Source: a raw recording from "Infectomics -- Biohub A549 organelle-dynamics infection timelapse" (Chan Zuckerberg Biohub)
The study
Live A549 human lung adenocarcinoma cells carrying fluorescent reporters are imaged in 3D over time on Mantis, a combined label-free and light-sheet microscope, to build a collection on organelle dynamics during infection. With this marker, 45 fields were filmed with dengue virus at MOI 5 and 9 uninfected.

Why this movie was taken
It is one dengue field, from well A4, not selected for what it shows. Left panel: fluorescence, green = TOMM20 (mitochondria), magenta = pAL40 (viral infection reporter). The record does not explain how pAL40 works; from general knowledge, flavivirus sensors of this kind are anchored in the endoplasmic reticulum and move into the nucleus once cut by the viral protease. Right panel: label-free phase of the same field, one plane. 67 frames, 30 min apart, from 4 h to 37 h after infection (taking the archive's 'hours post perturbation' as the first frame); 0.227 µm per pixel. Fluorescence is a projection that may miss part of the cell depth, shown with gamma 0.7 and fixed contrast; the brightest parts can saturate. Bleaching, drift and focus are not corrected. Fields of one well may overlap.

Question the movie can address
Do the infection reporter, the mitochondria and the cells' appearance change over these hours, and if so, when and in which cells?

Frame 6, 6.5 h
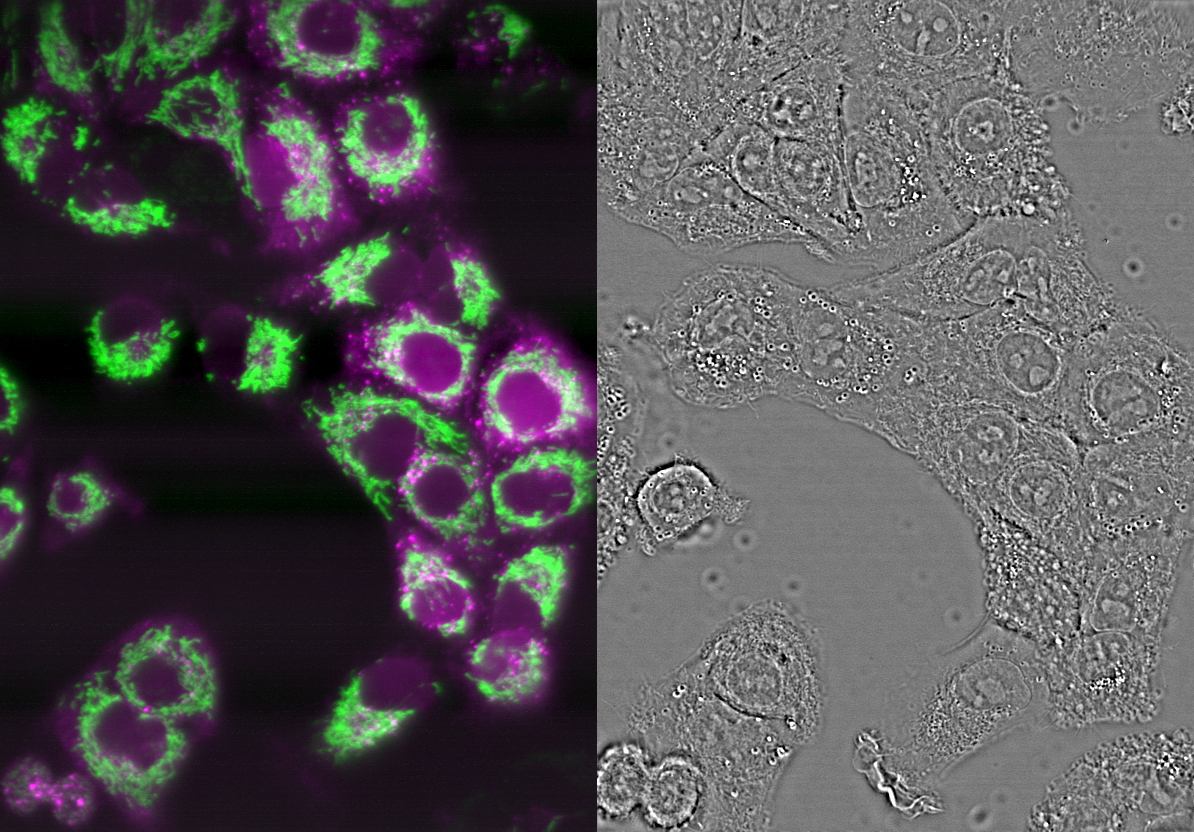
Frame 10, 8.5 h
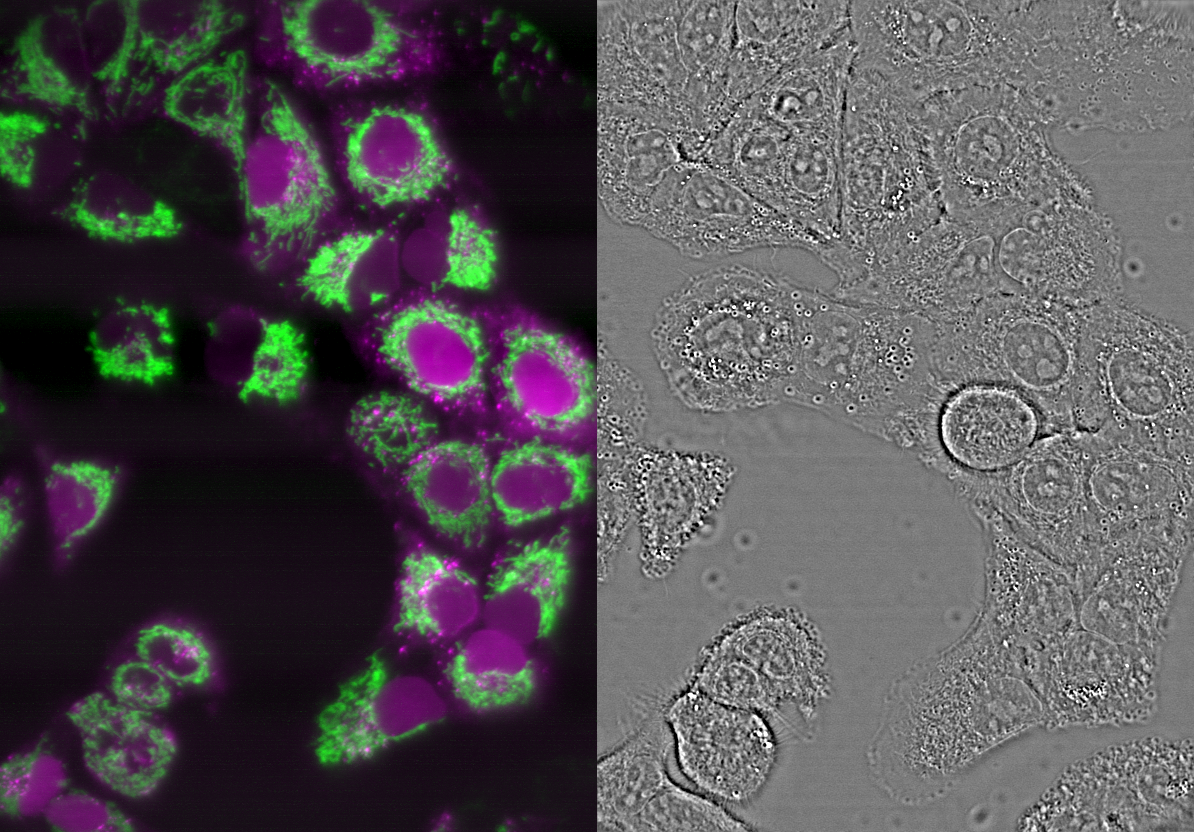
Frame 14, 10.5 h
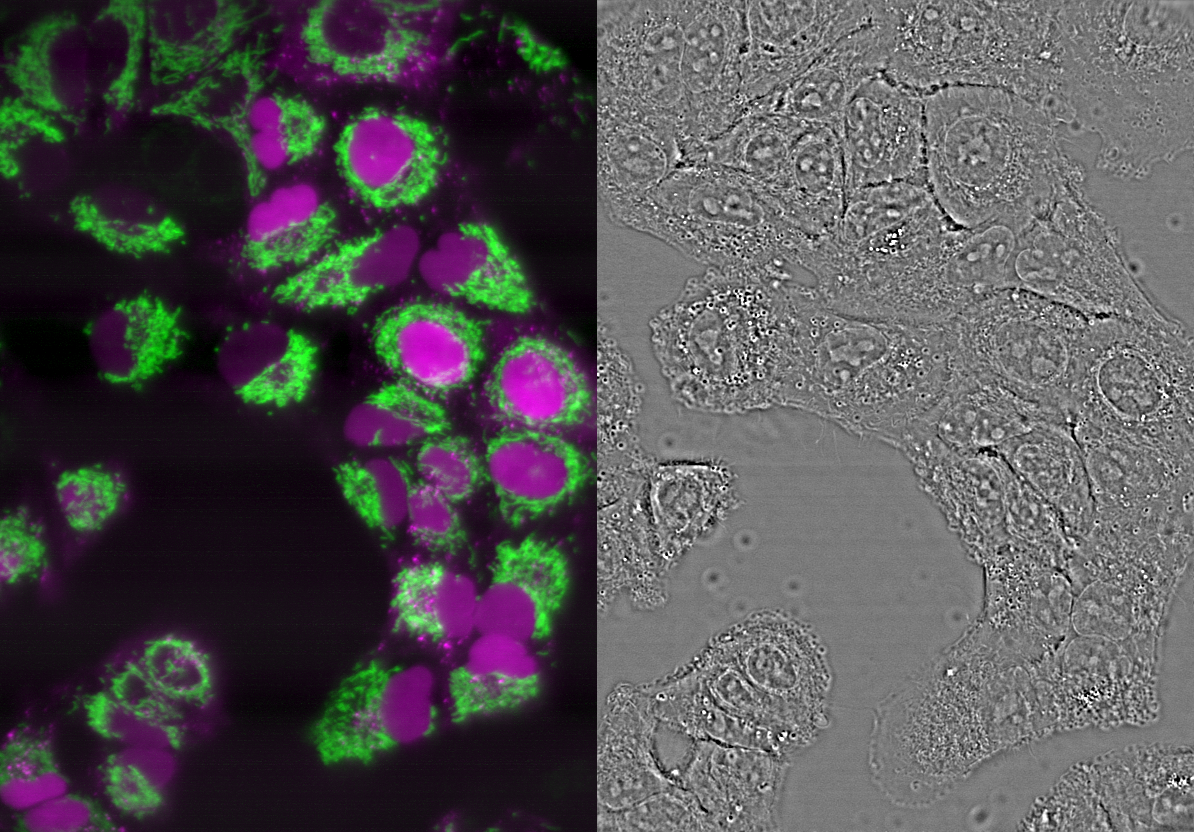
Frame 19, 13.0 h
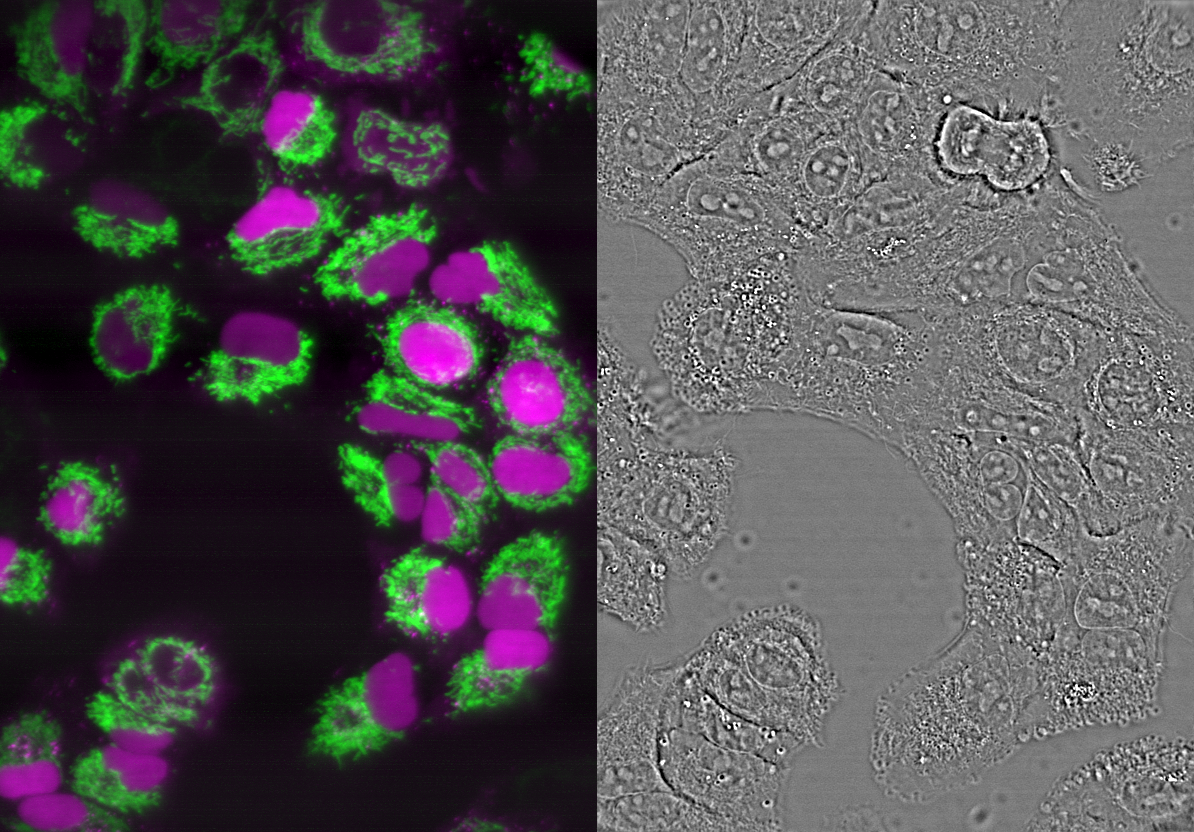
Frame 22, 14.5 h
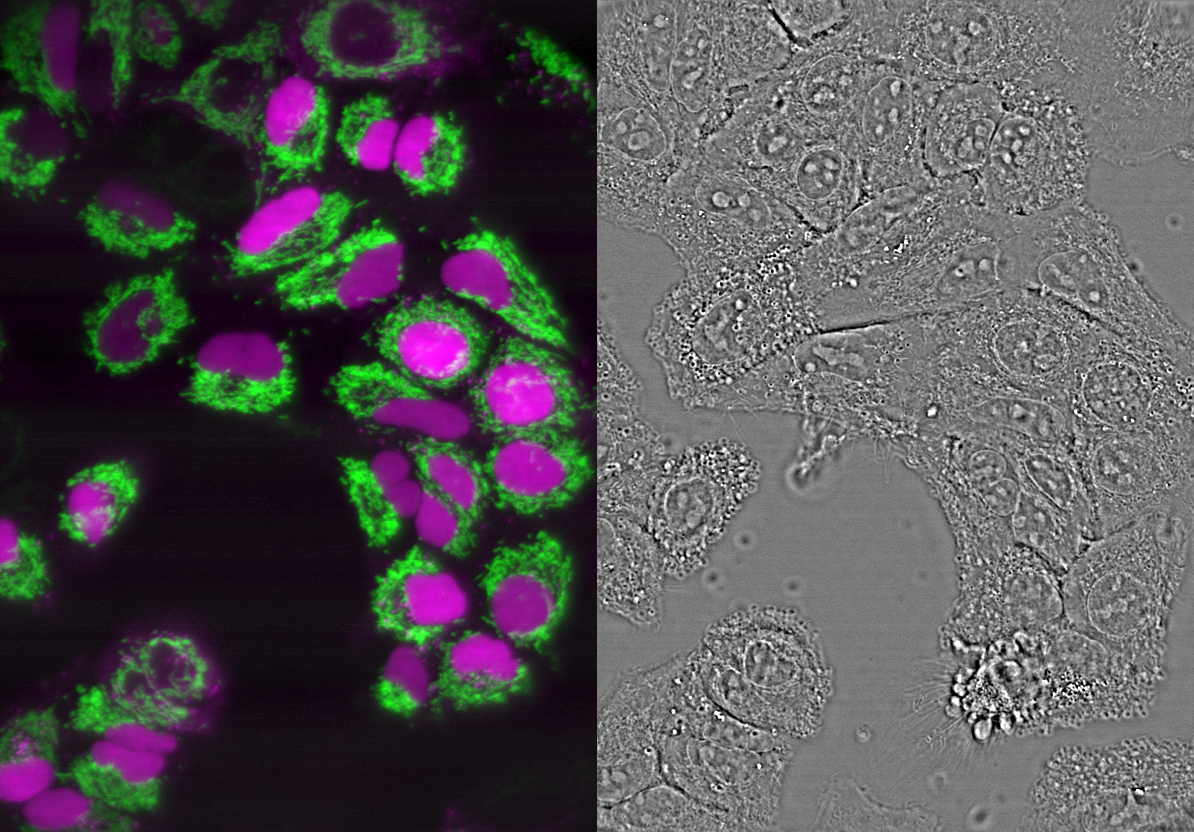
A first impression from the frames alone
Mitochondria may stop fragmenting fully at mitosis as infection proceeds. Seen: TOMM20 is largely short and scattered in the 5.5 h mitotic cell and mixed or granular at 8.5-9.5 h. It lies as long, separate threads in the dividing reporter-positive cells at 13.0 h and 27.0-27.5 h. Established: mitotic entry normally drives DRP1-dependent fission, and one line of dengue work reports mitochondrial elongation. Inference: infection may oppose mitotic fission, which would show up as a fission defect at division even though interphase networks look normal. Only a few cells are involved, and they are at different mitotic stages: the 13.0 h cell is already cleaving, so 27.0-27.5 h is the fairer comparison with 5.5 h.

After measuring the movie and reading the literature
Long mitochondria at division: no shown infection effect
A few cells dividing late in dengue infection keep long mitochondrial threads, but some early-infection and uninfected dividing cells do too and other late infected cells break theirs up fully, so an effect of infection is not shown and a small one is not excluded.

Mitochondria are normally cut into short pieces as a cell enters mitosis and lengthen again around cytokinesis (review). The first reader proposed that dengue opposes the cutting, because dividing cells looked fragmented at 5.5 h and threaded at 13.0 and 27 h.

First, what could not be tested: true 3D length, strict stage matching (most chromosomes cannot be read in phase) and DRP1 phosphorylation. The cause is therefore untested.

The threaded cells are real. The cell beside the gap had a reporter-filled nucleus, rounded up with separate long mitochondria at 27.0 h, and had become two daughters by 28 h. The 13.0 h cell is already cleaving, and 3 of 4 uninfected cells at anaphase or cleavage were threaded too. The early contrast is weaker than described: the 5.5 h cell is mixed and the 8.5 h cell has long threads.

I scored and measured 59 crops of mitotic cells from four dengue and two uninfected movies. Threads before cleavage were seen in 2 of 15 early dengue, 5 of 12 late dengue, 1 of 6 early uninfected and 1 of 12 late uninfected cells. Late dengue against late uninfected gives p = 0.155, against early dengue p = 0.185. Measured length did not change between early and late dengue (4.27 and 4.33, p = 0.83).

Some numbers lean towards the first reader. In this movie threads go from 1 of 5 early to 3 of 3 late cells (p = 0.06), and late dengue is longer than late uninfected (4.33 against 3.84, p = 0.11). The rise is not seen in the 3 other dengue movies, two of which have few cells.

Other observations lean against. Two late reporter-positive cells in B4 broke up completely. One threaded late cell, at 19.0 h, was reporter-dark before and after division, and it and one other threaded cell look like anaphase; without such cells the count is 3 of 10 against 1 of 11 (post hoc). The 27 h cell's measured length nearly halves in 30 min, so single cells are a weak guide.

Projection, saturation of early frames and fading could have contributed; equalising brightness did not change the result, but a methods paper warns that projection distorts such cells.

Stage and cell-to-cell variation are enough to explain the sequence, by inference. Dengue work in A549 reports impaired fusion and unchanged phospho-Drp1. The record has no paper. An infection effect is not shown; a modest one is not excluded. The score is low.

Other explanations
1. Stage mismatch. Explains the 13.0 h cell and probably the 19.0 h and B4 18.5 h cells. Does not explain 27.0-27.5 h (slit like a metaphase plate) or A3 25.0-25.5 h (visible plate). A component of the best explanation.

2. Projection, overlap, saturation or bleaching. Could have produced part of it: green mean fell from 48.4 to 29.7 and saturated green pixels from 1.1% to none, crowded bright cells hide thread length, and maximum projection is reported to distort mitotic mitochondria. Against: equalising brightness and noise did not change the outcome, and uninfected late cells, similarly faded, were not more threaded (1 of 12). Not testable further without z-stacks. A component, not separable.

3. Infection opposes mitotic fission. For: threaded reporter-positive cells in A4 (15.5, 27 h) and A3 (25 h); 5 of 12 vs 1 of 12. Against: not significant, no change in length between early and late dengue, full break-up in two reporter-positive cells, one threaded reporter-dark cell. About 10%.

4. Infection increases fragmentation in a subset, as mitofusin cleavage would predict. For: the two dotted B4 cells. Against: the share of dots is equal in late uninfected cells (4 of 12). About 5%.

Remaining ~10%: something else, for example differences between wells or clones.

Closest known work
Nearest opened: PMC8595210, review of mitochondrial dynamics in mitosis. Same: fission at entry, elongation beginning at telophase/cytokinesis. Differs: no infection; it describes full fragmentation through anaphase, whereas a minority of pre-cleavage cells here (2 of 18 uninfected) are threaded.

PMC4696832 (opened), dengue in A549: protease cleaves MFN1/2, fusion impaired, Drp1 and pS616-Drp1 similar during infection. It lends no support to a fission block. Differs: the passages read do not concern mitosis.

PMC13398926 (opened), RoundMi: TOMM20 length in mitotic cells, DRP1-KO cells longer, maximum projection distorts morphology. Differs: no virus.

PMC11076292 (opened): metaphase actin wave moves mitochondria. Background.

Abstract only: PMC3542011, fragmentation in G2/M; PMC5180086, Zika mitosis abnormalities in neural progenitors.

The dengue elongation work the first reader mentions was not found by my searches. What would be left as new: only a dengue effect on mitochondrial length at division, and that is not established here.

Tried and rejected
Skeleton component length merged crowded mitochondria and failed to separate visibly dotted from threaded cells. High-dip watershed (h = 0.2-0.3) was noisy; h = 0.1-0.15 was kept after the synthetic control. Five of 59 crops were left unscored (neighbours, blur). My first count kept only one frame per cell and so gave 4 of 12; it depended on which frame was kept (3 to 5 of 12), now reported both ways. Formal stage sorting from phase was abandoned because most plates cannot be read. Reporter level inside the rounded cell was not used, as the reporter spreads at division. Low-score detections were not screened, so mitoses are missed in all movies.

